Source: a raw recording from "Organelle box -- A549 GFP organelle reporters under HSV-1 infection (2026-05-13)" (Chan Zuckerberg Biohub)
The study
Live A549 human lung adenocarcinoma cells, each well carrying one GFP-tagged organelle marker, were left uninfected or infected with mCherry-tagged herpes simplex virus 1 at MOI 3 and imaged by spinning-disk confocal. The collection allows organelles to be compared with and without infection.

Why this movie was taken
It is one field of control well D4, one of 9 uninfected fields with this marker; 16 infected fields come from another well, C4. Top left: GFP-tagged EEA1, an early endosome marker, as a maximum projection that may not span the cells' whole depth. Top right: label-free phase reconstructed from brightfield, one plane. Bottom left: the virus's mCherry channel, one plane; no virus was added here. Bottom right: Hoechst (DNA), one plane. Eight frames, at 0 to 21 h in 3 h steps, timed from virus addition to the infected wells; cells can move, divide or detach unseen between frames. 0.352 µm per pixel. Fluorescence is shown with gamma 0.7 and fixed contrast; bright parts can saturate. Bleaching, drift and focus are uncorrected. Fields of one well may overlap and are not independent replicates.

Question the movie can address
What do the EEA1 signal, the cells and their nuclei look like over 21 h without virus, and does anything change?

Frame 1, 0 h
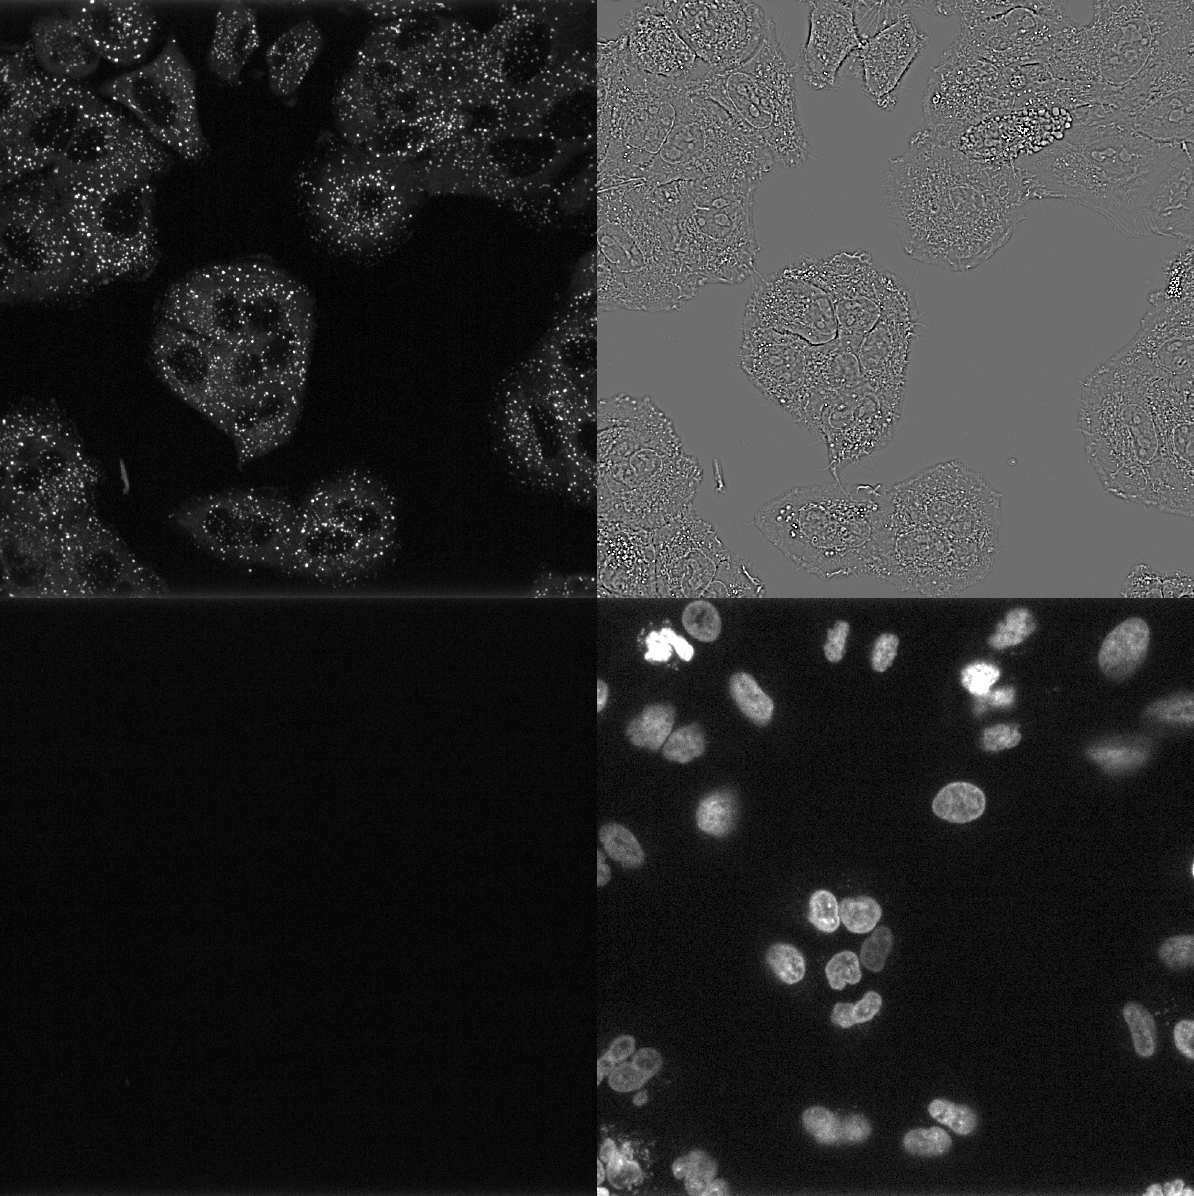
These A549 lung carcinoma cells are taking up membrane and fluid, and their early endosomes receive and sort this cargo for return to the surface or for degradation. EEA1 is known from other work to bind Rab5 and the lipid PI3P on these endosomes and to tether them for fusion (PMC12162657), so tagged EEA1 shows where the compartment sits and how much of the protein is on membranes. With no virus added, this well gives the baseline against which endosome changes in infected cells can be judged.

At 0 h the cells form flat epithelial islands, with about a third of the substrate still open. EEA1 marks many separate puncta scattered through the cytoplasm, crowded around the nucleus in some cells, over a dim haze that is probably unbound cytosolic protein; dark nuclei show that the tagged protein is largely excluded from them. The mCherry channel is essentially dark, as expected.

Division may already be under way: at the top, two small cells with small, compact nuclei meet only at a narrow point, probably sisters late in cytokinesis. Most nuclei are oval with textured chromatin, but several are lobed or tightly paired, and some cells may be multinucleate. A few very bright, clumped Hoechst bodies, some ringed by specks, probably belong to dying cells or their remains, and one cell in the upper right island is packed with refractile granules or vacuoles. The culture therefore starts mostly healthy, with some background stress or death unrelated to virus.

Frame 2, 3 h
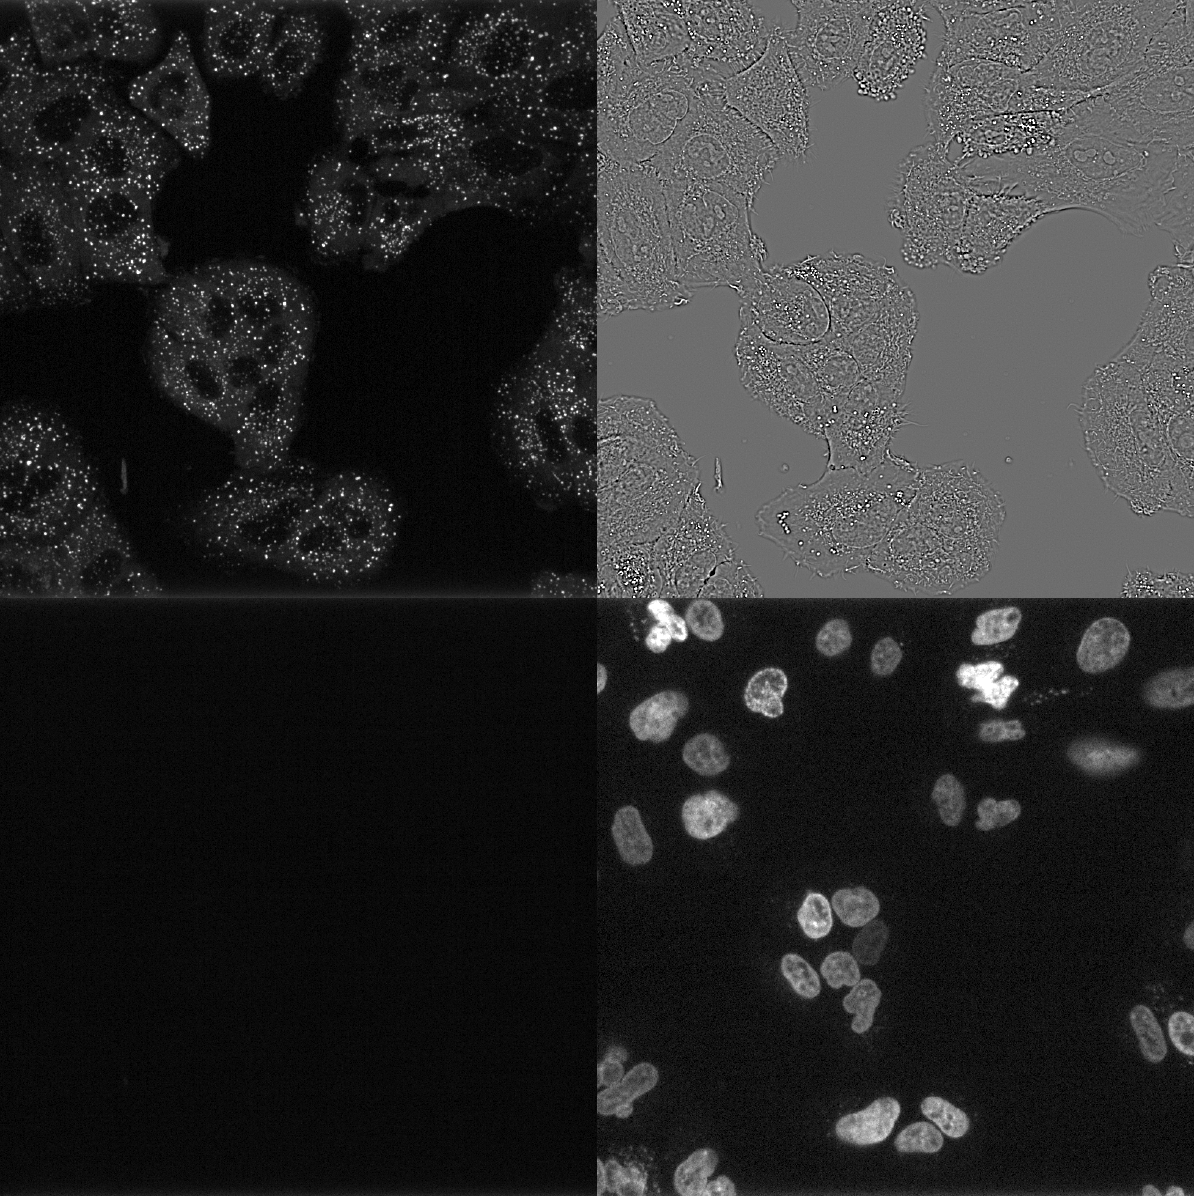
The uninfected cells are still moving, spreading and probably dividing, while their early endosome network keeps its form. In the lower lobe of the upper right island, a broad cell with one large nucleus has been replaced by two cells with smaller nuclei and a boundary between them. It probably divided between frames, although a neighbour moving in is possible. Both cells contain EEA1 puncta, as expected if endosomes are shared at division.

The central island has extended its lower margin to meet the pair below, and it now also touches the upper left island. In that island, one nucleus has gone from smooth to coarsely clumped chromatin, perhaps entering prophase or under stress.

EEA1 remains punctate and excluded from nuclei, so endosome identity appears stable. The very bright, lobed Hoechst bodies persist where cells remain flat with EEA1 puncta, which weakens my reading of them as dying cells; abnormal nuclei or engulfed debris are alternatives. mCherry stays dark.

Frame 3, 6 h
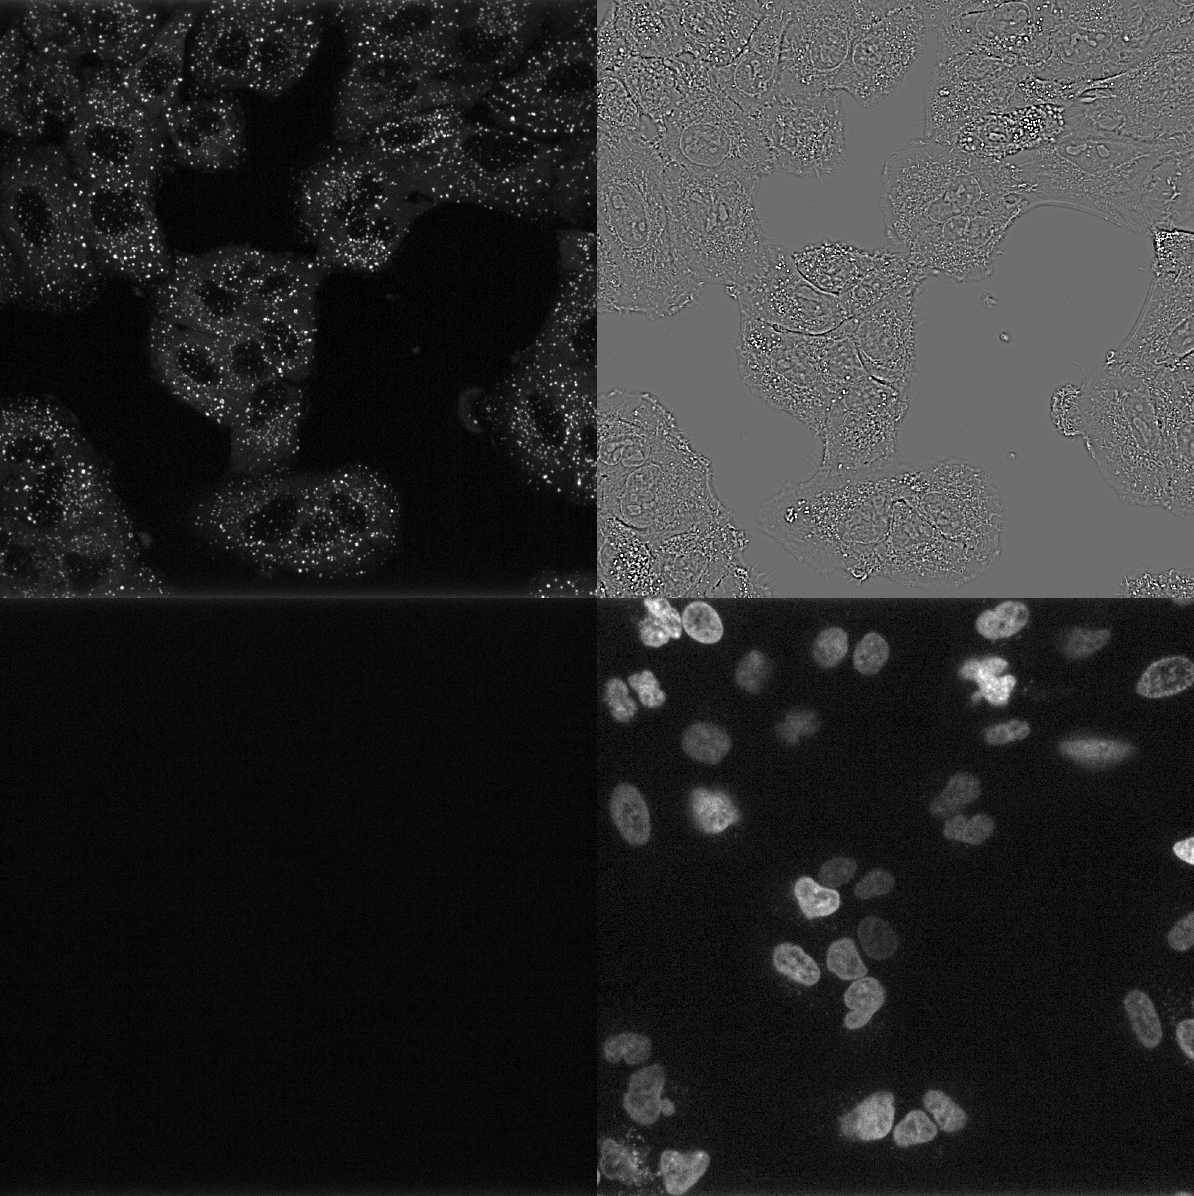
The control cells are growing and spreading, and probably dividing, without visibly remodelling their early endosomes. In the upper left island, the cell with clumped chromatin has given way to two cells with smaller, fainter nuclei, which supports prophase over stress. A large nucleus nearby has probably also divided, since two similar, coarsely textured nuclei now lie there. In the central island, two small, dim nuclei replace one larger one. DNA shared between daughters would fit their lower Hoechst signal, but part of the drop is general: a nuclear pair below the island that has not divided lost about a third of its signal over the same 3 h, and focus could contribute too. At the far edge of the upper right island, one nucleus now has a bright rim and clumped chromatin, perhaps prophase.

The refractile, blebbed cell at the top has flattened against its neighbour, so that blebbing was reversible, perhaps respreading after division.

The pair in the upper right island's lower lobe now shows two close nuclei and no clear boundary. Overlapping flat cells often hide their borders in phase, so two separate cells remain the likelier reading, though incomplete cytokinesis is possible. This lobe has spread to meet the central island.

EEA1 remains punctate in the apparent daughters, and mCherry stays dark.

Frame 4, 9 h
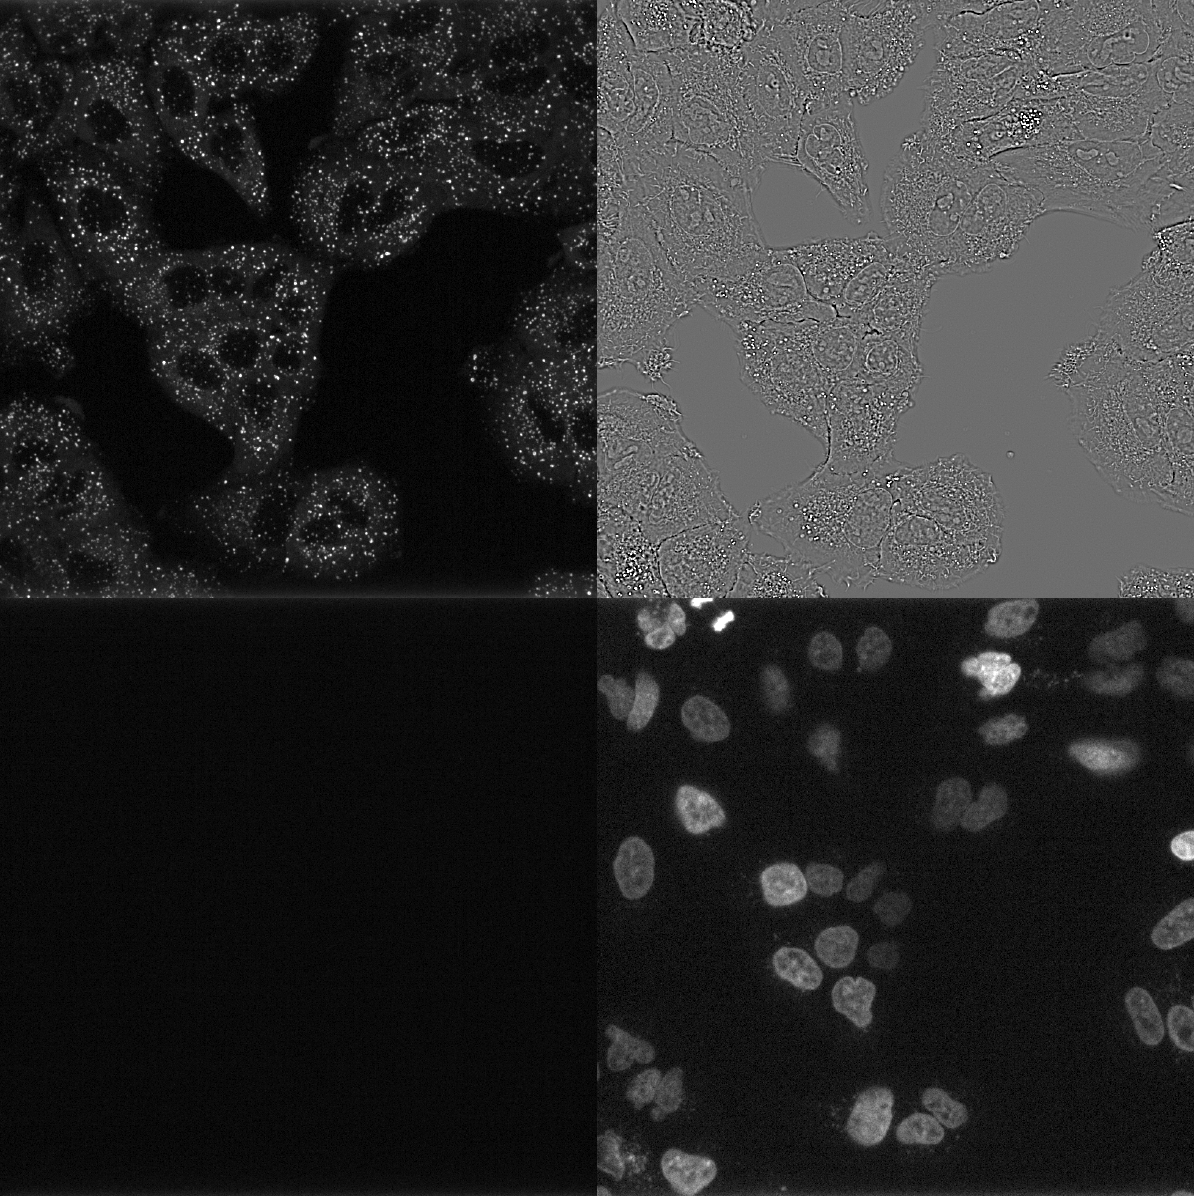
These uninfected cells are still dividing, now caught in the act. At the top of the upper left island, an oval nucleus has given way to two compact, intensely Hoechst-bright bodies in a rounded, granular cell, most likely sister chromatids separated in anaphase or telophase. Nearby, the paired nuclei that were small and crumpled at 6 h are smoother and fainter, as expected if daughter chromatin has decondensed, which supports the division I inferred. In the central island, two small, very dim nuclei replace one dim nucleus, probably another division; their Hoechst signals add up to about that of the nucleus they replace. In the upper right island, the nucleus with clumped chromatin is gone and two fainter nuclei lie in its area, probably its daughters.

The upper right lobe still holds two abutting nuclei among a shared ring of EEA1 puncta, with no boundary resolved between them. That does not distinguish one binucleate cell from two overlapping sisters.

A cell at the upper left island's free edge has narrowed into a taper pointing toward the upper right island. Puncta extend into the taper, so its endosomes have followed the change in shape. Elsewhere EEA1 remains punctate, and mCherry stays dark.

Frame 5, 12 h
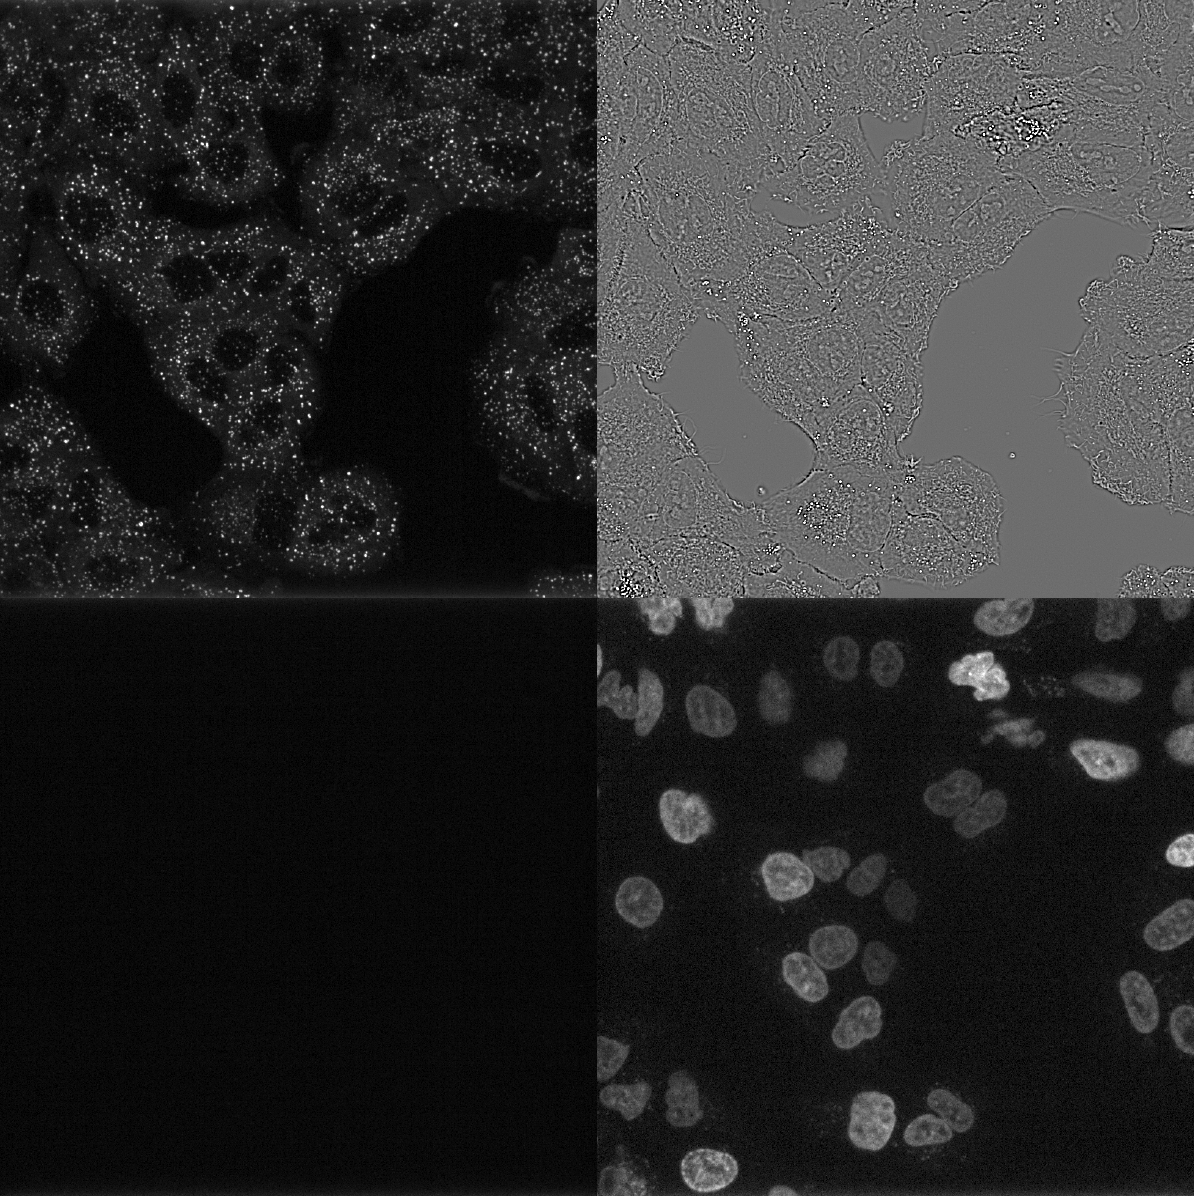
The uninfected cells are completing division and closing gaps, with one possible case of cell damage. At the top of the upper left island, the two compact chromatin bodies are gone and a fainter, lobed nucleus lies close by in a flatter cell, as expected if a daughter has re-formed its nucleus and respread. The other daughter cannot be identified with confidence. In the lower left island, one nucleus now has a bright rim and clumped chromatin, probably entering prophase. In the upper right lobe, a line now runs between the two abutting nuclei, which favours two neighbouring cells.

In the upper right island, the cell packed with refractile material has lost its oval nuclear outline. Its chromatin is now ragged, with small outlying pieces, but not intensely condensed. The cell may be dying, or vacuoles may be deforming the nucleus.

The tapered edge cell has pulled in its point and broadened, so the taper was a transient shape. The lower left island now appears to meet the pair below the central island. The right island has spread too, its margin advancing by more than 10 µm in places while only a small, blebbed lobe pulled back, leaving thin, probable retraction fibres. Open substrate has fallen from about a quarter of the field to about a sixth.

EEA1 stays punctate and excluded from nuclei in spreading and retracting cells alike, and mCherry stays dark.

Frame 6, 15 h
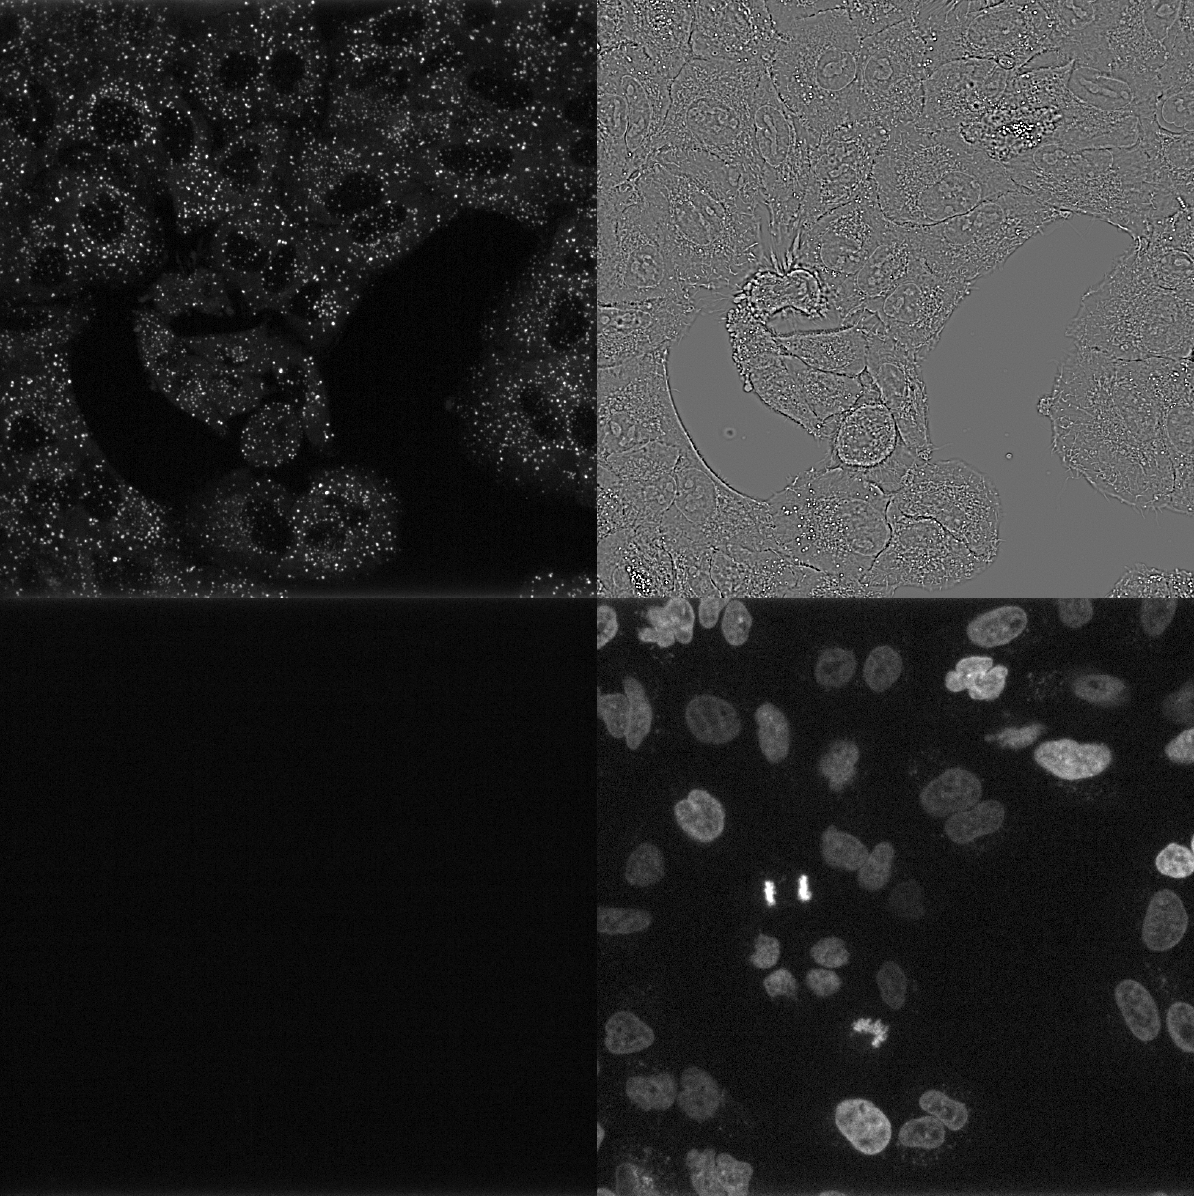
The central island's cells have entered a burst of division, with neighbours at successive stages. The uppermost shows anaphase: two compact, parallel chromatin plates lie about 12 µm apart in a rounded, indenting cell still tethered by probable retraction fibres. Below it, two nuclei have become four small ones, most likely two new sister pairs. The next cell down has rounded around irregular, condensed chromosomes, consistent with prometaphase or early metaphase. This clustering may reflect shared ancestry. In the lower left island, the nucleus that had clumped chromatin has been replaced by two crumpled, abutting ones, probably another division, and two nuclei now lie where the top anaphase was, so both its daughters are probably present.

EEA1 remains punctate in all these cells. Only in the anaphase cell are the spots clearly dimmer, at roughly 60% of their typical strength before division; the rounded cell and the new sisters match interphase neighbours. A mitotic change in endosome fusion or PI3P could explain one dim cell, but rounding and focus could too.

Elsewhere, spreading cells have closed gaps between islands. The refractile cell's chromatin is now a ragged strip without further condensation, leaving death unproven. A boundary runs between the abutting nuclei in the upper right lobe, supporting two cells. mCherry stays dark.

